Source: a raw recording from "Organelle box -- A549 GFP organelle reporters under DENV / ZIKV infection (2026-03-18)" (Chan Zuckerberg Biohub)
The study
Live A549 human lung adenocarcinoma cells, each well carrying one GFP-tagged organelle marker, were imaged in 3D every 6 h on a spinning-disk confocal, in two uninfected wells, a Dengue-virus well and a Zika-virus well. The collection allows organelles and cell shape to be compared with and without infection.

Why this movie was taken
It is one field of an uninfected control well (B4), one of 17 uninfected fields with this marker; it was not chosen for what it shows. Left: GFP-tagged ATG101, a marker for autophagosome formation sites, as the archive's maximum projection, which may not span the cells' whole depth; gamma 0.7, fixed contrast, brightest parts can saturate. Right: label-free phase of the same field, one plane, reconstructed from brightfield. No virus was added to this well. There are only 4 frames, at 0, 6, 12 and 18 h after the first; 0.353 µm per pixel. Cells can move, divide or detach unseen between frames. Bleaching, drift and focus are not corrected. Fields of one well may overlap.

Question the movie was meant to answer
In uninfected cells, how are the ATG101 signal, cell shape and cell number distributed, and do they change over 18 h?

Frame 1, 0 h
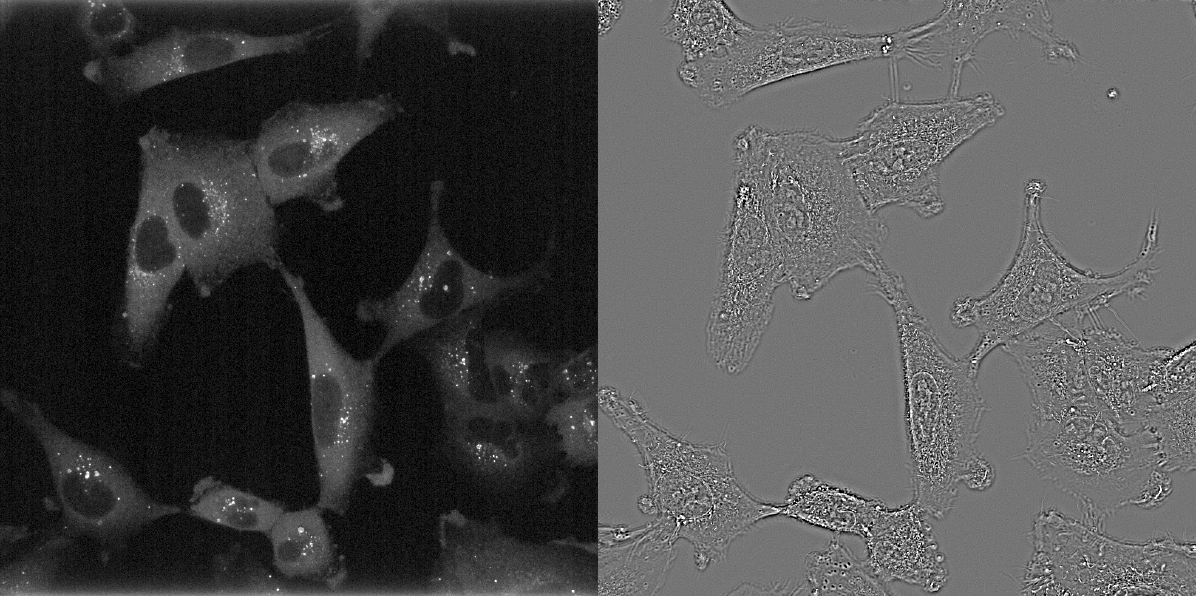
These A549 cells, a lung adenocarcinoma line with epithelial origins, are in a sparse, well-spread state with low-level ATG101 puncta. ATG101 binds ATG13 within the ULK1 complex, with FIP200, which starts autophagosome formation. In other fed cells, mTORC1 restrains this complex, leaving most of it dispersed in the cytosol; when autophagy starts, it gathers into short-lived puncta near the ER. Here the diffuse ATG101 pool fills the cytoplasm and is largely excluded from the nuclei, which stand out as dark ovals, while most cells also carry puncta, often clustered beside the nucleus. That fits basal autophagy, but the larger, brighter spots could instead be autofluorescent lysosomes or aggregated tag, and one still image cannot show turnover.

Roughly fifteen or more cells, some cut by the field edge, leave much substrate bare. Some stretch into spindles or triangles with thin processes and fine fibres, consistent with adhesion and migration, while others touch in small groups. None is clearly rounded for mitosis. The two small, adjoining cells near the bottom may be recent daughters, though no division was seen. With no virus added, the next 18 h test how far puncta, shape and number vary on their own.

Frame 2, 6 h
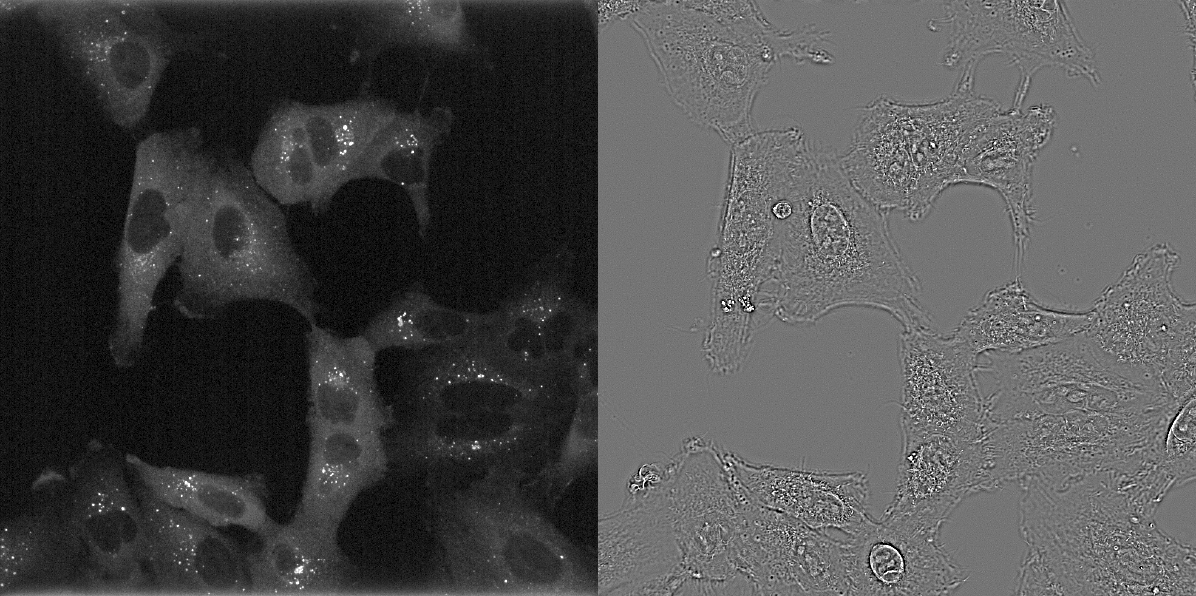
The cells appear to be proliferating and rearranging without a clear shift in autophagy. Where one spindle cell with a single nucleus lay, two nuclei now sit end to end, each with an ATG101 cluster on its outer side. That mirror arrangement suggests an unseen division: in other cells, daughter centrosomes often lie at opposite poles after mitosis, and dynein gathers vesicles around them. The cytoplasmic ATG101 looks continuous, so a binucleate cell or closely apposed daughters are both possible. The bright cell to the right of the upper-left group, which had one nucleus, now holds two side by side, again with ATG101 clusters on both outer flanks, so it may be a second pair. Two parallel nuclei on the right also carry puncta on their outer flanks, but several nuclei already lay there at 0 h, so they may be old neighbours.

The long-armed triangular cell is gone from its place. A compact cell lies there, joined by a thin strand to a new cell above, so they could be its daughters or a cell that migrated in. The stretched bright cell at the top has also gone from its place. Cells now cover about 61% of the substrate, up from 53%. Bright ATG101 spots stay near 4.5 to 5 per 1,000 µm² of cell, consistent with basal activity. In other cells ATG13 stays at a forming autophagosome for only about 3 min (PMC7138195), so 6 h sampling cannot follow one site.

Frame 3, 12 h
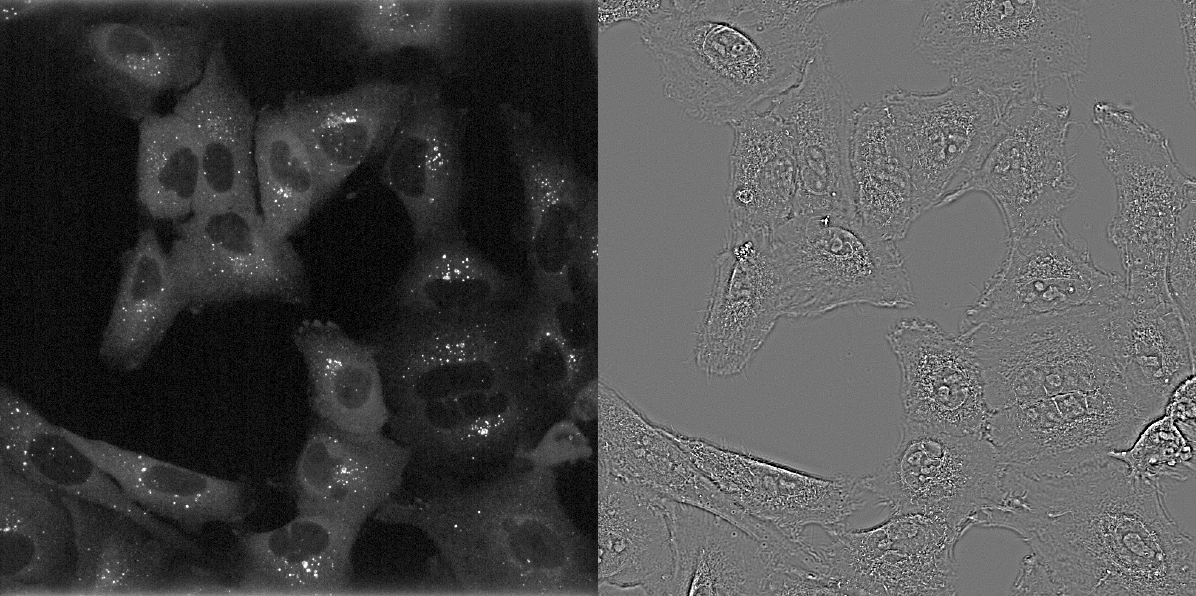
The cells are still proliferating and packing together, while ATG101 stays in its basal pattern. Where two stretched cells lay at upper left, four smaller cells with one nucleus each now adjoin. Two unseen divisions are the simplest reading, though a neighbour could have migrated in. All four have a fairly bright diffuse ATG101 pool and mostly fine puncta, like the two cells before them, as expected if daughters share the parent's cytoplasm and expression level.

The end-to-end nuclei now lie in visibly separate cells, the upper one with a lobed free edge, so daughters fit better than the binucleate option. The two nuclei that shared the bright cell beside the upper-left group also now sit in distinct cells, one nucleus indented, which favours a division there too. The parallel nuclei on the right remain close, still flanked by ATG101 clusters, with no clear cell boundary resolved between them.

At the right edge two compact, high-contrast cells touch; they may be recent daughters, retracting or dying. More dim cells fill the right side, and cover reaches about 73%. Bright ATG101 spots number about 5.7 per 1,000 µm² of cell, a small rise over 6 h with no field-wide surge that would suggest induced autophagy.

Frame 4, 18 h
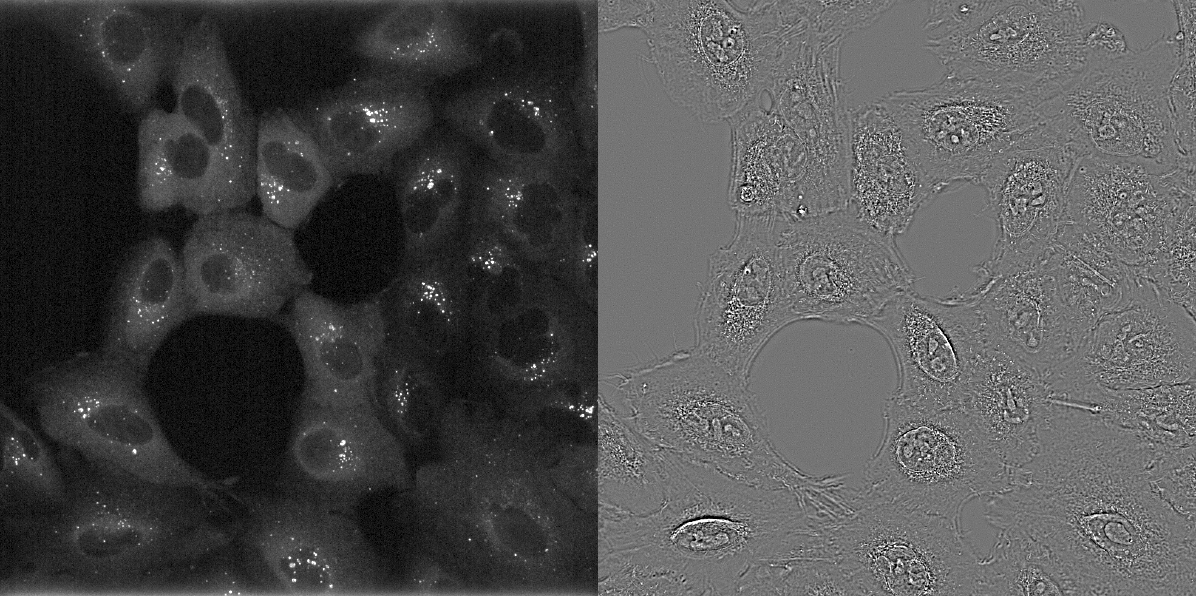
The cells have linked up into larger sheets, more by spreading and moving than by clear division: cover rises from about 73% to 82%, with open substrate still at the far left and top. The group on the upper left now meets cells below and to the right, splitting the bare substrate between them into two enclosed gaps of roughly 1,200 and 2,300 µm². The lower spindle cell, if it is the same one, has broadened and moved up to meet its neighbour, and the cell with the lobed edge has lost its lobes where it made contact. The gap margins are smooth and concave. In epithelial colonies, concave edges assemble actin cables that contract (PMC10482382), so similar bundles may span these margins, though actin is unlabelled.

I count roughly 22 to 24 nuclei, close to the 12 h number, so net growth is hard to separate from cells entering or leaving. The compact cells at the right edge are no longer recognisable. The parallel nuclei on the right are gone from their place and cannot be matched to the dim nuclei around it, so whether they shared a cell stays open.

ATG101 clusters remain juxtanuclear. A few cells show larger spots, perhaps merged or overlapping structures, but bright spots stay near 5 per 1,000 µm² of cell. Across 18 h, crowding and shape changed far more than the ATG101 pattern, consistent with basal autophagy, though flux was not measured.

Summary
ATG101 helps hold together the ULK1 complex, which starts autophagosome formation. In these A549 cells it forms a diffuse cytoplasmic pool, largely excluded from nuclei, plus puncta often clustered beside the nucleus. At 0 h about fifteen cells, many spindle-shaped or triangular, leave nearly half the substrate bare. By 6 h two nuclei lie where one spindle cell had one, with ATG101 clusters on their outer sides, and a bright cell above has likewise gone from one nucleus to two. By 12 h both pairs occupy separate cells, so unseen divisions are likely. Between 6 and 12 h two cells at upper left give way to four, probably by division, though migration could contribute. By 18 h spreading and movement have joined most cells and enclosed two gaps, while open substrate remains at the far left and top. Neighbour contact probably restricts protrusion, which would explain the fewer long processes. The ATG101 pattern changes little, which fits basal autophagy, but frames 6 h apart cannot show initiation rate or flux: in other cells ATG13 stays at a forming site for only about 3 min (PMC7138195).

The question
Partly answered. ATG101 is diffuse with mostly juxtanuclear puncta in all four frames. Its level and spot size vary between cells. Bright spots number 4.9, 4.5, 5.7 and 5.2 per 1,000 µm² of cell at 0, 6, 12 and 18 h, with no sustained trend; two other uninfected fields give 3.5 to 5.7. Shape changes clearly, from elongated and isolated at 0 h to broader and more connected at 12 and 18 h, as cover rises from about 53 to 61, 73 and 82%. Visible nuclei rise from roughly fifteen to about twenty-two to twenty-four, mostly by 12 h, then roughly level off, but movement across the field edge prevents a growth rate. Small changes in signal need per-cell segmentation and a bleaching control, and the projection may miss depth. One field cannot represent all uninfected cells.

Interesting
1. The upper-left group keeps a diffuse pool about twice as bright as cells on the right, with mostly fine puncta, from 0 to 18 h, while the dimmer cells carry more very bright spots. The neighbouring upper pair has both a bright pool and coarse clusters, so the two features are not simply opposed. This could be inherited reporter expression or different autophagy states. The contrast is fairly clear; its cause is not. Lineage tracking, with FIP200 and WIPI2 staining, would test it.

2. Two parallel nuclei on the right have ATG101 clusters on opposite outer flanks at 6 and 12 h, then are gone from that place at 18 h. They could be closely apposed daughters, a binucleate cell after failed cytokinesis, or neighbours that drew together, since several nuclei already lay there at 0 h. I am unsure. Membrane and centrosome labels with imaging every few minutes would separate these and test whether clusters follow centrosomes.

3. The enclosed gaps have smooth, concave margins at 18 h, and some free edges there were already concave at 6 h. Contractile actin arcs or cables could bridge the cells, as at concave edges of other epithelial colonies (PMC10482382), or crawling could shape the edges. The shape is clear, the mechanism a guess. Actin and myosin imaging, with a myosin inhibitor, would test it.

